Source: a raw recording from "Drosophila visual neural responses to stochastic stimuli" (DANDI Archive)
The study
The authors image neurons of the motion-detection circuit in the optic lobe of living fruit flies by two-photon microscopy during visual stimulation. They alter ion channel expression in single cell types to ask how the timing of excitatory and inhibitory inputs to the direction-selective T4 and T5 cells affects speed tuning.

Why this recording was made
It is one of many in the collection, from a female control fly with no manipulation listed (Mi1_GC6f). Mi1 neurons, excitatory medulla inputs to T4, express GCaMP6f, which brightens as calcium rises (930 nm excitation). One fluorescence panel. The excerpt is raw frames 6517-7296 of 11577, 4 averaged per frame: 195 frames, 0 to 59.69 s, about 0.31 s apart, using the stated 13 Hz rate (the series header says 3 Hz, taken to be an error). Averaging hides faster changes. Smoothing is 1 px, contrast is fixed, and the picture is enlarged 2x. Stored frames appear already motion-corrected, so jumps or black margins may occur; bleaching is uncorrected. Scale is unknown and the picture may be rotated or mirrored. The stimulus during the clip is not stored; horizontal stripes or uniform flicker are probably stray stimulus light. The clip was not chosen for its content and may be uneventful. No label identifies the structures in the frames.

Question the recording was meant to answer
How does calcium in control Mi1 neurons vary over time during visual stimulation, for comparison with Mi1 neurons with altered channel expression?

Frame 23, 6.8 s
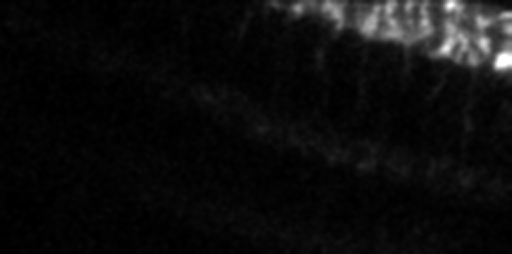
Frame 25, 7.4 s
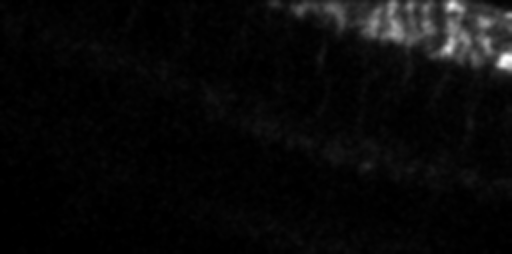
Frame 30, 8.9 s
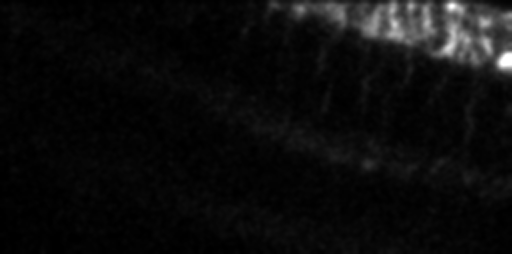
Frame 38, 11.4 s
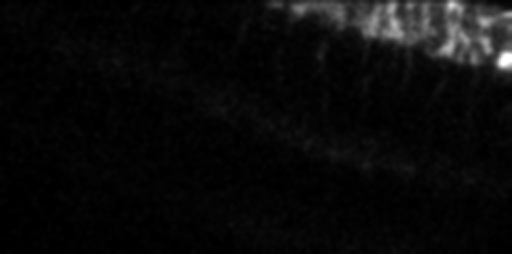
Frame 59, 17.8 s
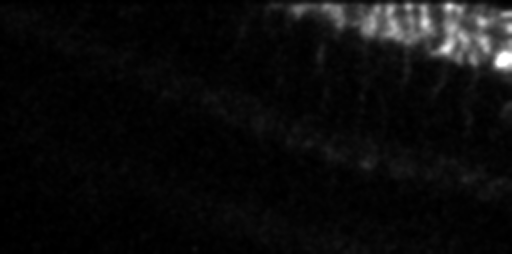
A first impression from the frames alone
The deepest shared lows, and most of the highs, recur about every 10 s. The shared lows in the notes fall near 4.9, 13.5-15.4, 23.7-24.6, 34.8, 44.0-44.9 and 55.1 s. Highs fall near 9.2-10.5, 18.8-20.0, about 29, 35.4-37.5, 49.2-50.2 and 59.1 s. Most of these are roughly 10 s apart, or about 130 raw frames at the assumed 13 Hz, and the notes did not remark on it. A repeating stimulus epoch with a round duration could pace Mi1 calcium this way through L1. A slow behavioural or brain-movement rhythm could also do it, since several lows include defocus. The pattern is a post hoc reading of about six cycles. The 34.8 s dip is brief, the high in that cycle starts early, and other dips (7.4, 26.2, 38.2, 47.7 s) lie between, so chance remains a serious alternative.

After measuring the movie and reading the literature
Mi1 ten-second rhythm follows the visual stimulus
In this fly, the ten-second rise and fall of calcium in Mi1 visual neurons is real and keeps step, in 6 of 6 cycles, with a display that seems to switch every five seconds between irregular flicker and a steady screen, as read from stray light in the same movie; calcium clearly followed the display in 3 of the 6 flies examined.

Limits first. No stimulus log exists for this clip, only 780 of 11577 raw frames were supplied, and the source paper could not be opened. Across flies the link is not general: calcium clearly follows the display in 3 of 6 movies, and phase lags do not cluster significantly over all six (p=0.14).

Mi1 neurons carry light-increment signals to T4. The first reader saw their calcium fall and rise about every 10 s and worried about chance or brain movement.

In this fly the rhythm is real. Arbors and the dim band share it (r=0.88), with autocorrelation peaks near 10, 20, 30 and 40 s. The 10.0 s peak takes about half of the variance, beyond AR(1) surrogates, and highs exceed lows in 6 of 6 cycles. Shifts carry almost none of it, regressing them out leaves the effect (0.214 to 0.205), and pattern fidelity is equal in highs and lows.

The stimulus left a trace. Dark regions carry faint row stripes that alternate between a regular fine pattern and an irregular broad one with 2.3-3.1 times larger frame-to-frame changes. This alternates at about 10 s in 5 of 6 movies. In the main movie a 5 s/5 s square fits the index at r=0.86 and calcium lags it by about 1.0 s. A clock from the fine line alone, in a corner away from the arbors, is weaker (square r=0.53) but gives the same answer in 6 of 6 cycles. A simpler stripe measure had missed it.

Could processing have made it? Smoothing and four-frame averaging hide fast changes but add no 10-s cycle. Stray light or its aliasing would be additive, and the dark area moves by 1.6 raw units against 178 in the arbors. Stored motion correction is unlikely, and the excerpt limits the claim to six cycles.

Elsewhere, following is clear in one ShDN fly (6/6 cycles) and one control (6/6, although its shifts also follow the stimulus), and not significant in one ShDN and two controls, one of them motion-damaged. This says nothing about genotype.

So the reader's repeating-epoch guess is supported here. That the states are stochastic flicker and grey, that L1 is the route, and that contrast rather than mean light matters are inferences. The nearest print is Mi1 GCaMP6f under 5 s ON / 5 s OFF flashes, PMC13211874. A visual neuron following its stimulus is ordinary; the use is that stray light can recover missing stimulus epochs.

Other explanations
Chance over six cycles: calcium AR1 p at most 0.0007 and a separate light clock of the same period and fixed relation (6/6 cycles). About 1%.
Brain motion or defocus: little 10-s power in shifts, effect survives shift regression, pattern fidelity unchanged. Slow axial movement that preserves the pattern is not excluded. About 2%. In rec_15982646 the shifts do follow the stimulus (-0.79 and 1.67 px on-off); its effect survives linear and quadratic shift regression (0.127), but motion may still contribute.
Stray light adding to fluorescence, or aliasing of display flicker by frame rate and averaging: arbors move about 100 times more than the dark area, multiplicatively and about 1 s late. About 1%.
Internal or behavioural oscillation coinciding with the display: needs the same period and phase; no behaviour recorded. About 3%.
Mean-luminance step instead of contrast (a variant of the best explanation, perhaps 25%): dark-region mean differs by -3% to +9% between states, with leaked fluorescence.

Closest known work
Nearest: PMC13211874 (opened, passages read). Mi1 GCaMP6f two-photon imaging with 5 s ON / 5 s OFF full-field flashes, 10 s per epoch; Mi1 rises at light onset, decays to a plateau and returns to baseline at offset. Same: cell type, indicator, 10-s paced calcium. Left as new: only that the pacing here seems to be irregular flicker against a steady screen, and that it is visible in the slow mean signal of 3 of 6 raw recordings.
PMC8371135 (opened, passages read): Tm9 flashes of 2 s with 4 s background; different cell and timing.
PMC11450186 (opened for a few search words): luminance gain control; nothing comparable in the passage returned.
PMC6079023 (abstract only): Mi1 calcium falls on optogenetic stimulation of L1; supports only the L1 to Mi1 sign.
PMC9474608: source paper, not accessible.

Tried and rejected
The 10%-brightest ROI missed the rhythm in some flies (rec_15982646 p=0.26, rec_15983021 p=0.71); an equal-weight dF/F over 40% of pixels gave spectral p=0.025 and 0.017. That ROI choice was made after seeing the first result, and under the stimulus-locked test only rec_15982646 holds. Fast-residual repetition across cycles (main r=0.28, others 0.13 or less) may be left-over edges and is not claimed. Joint phase from raw frame 0 was uninformative. Mean dark level and the first stripe measure failed in the main movie. The calcium permutation p in a check ignores autocorrelation and is not used. Phase-lag clustering across flies was not significant (p=0.14; p=0.22 without the damaged movie). Two scripts failed.

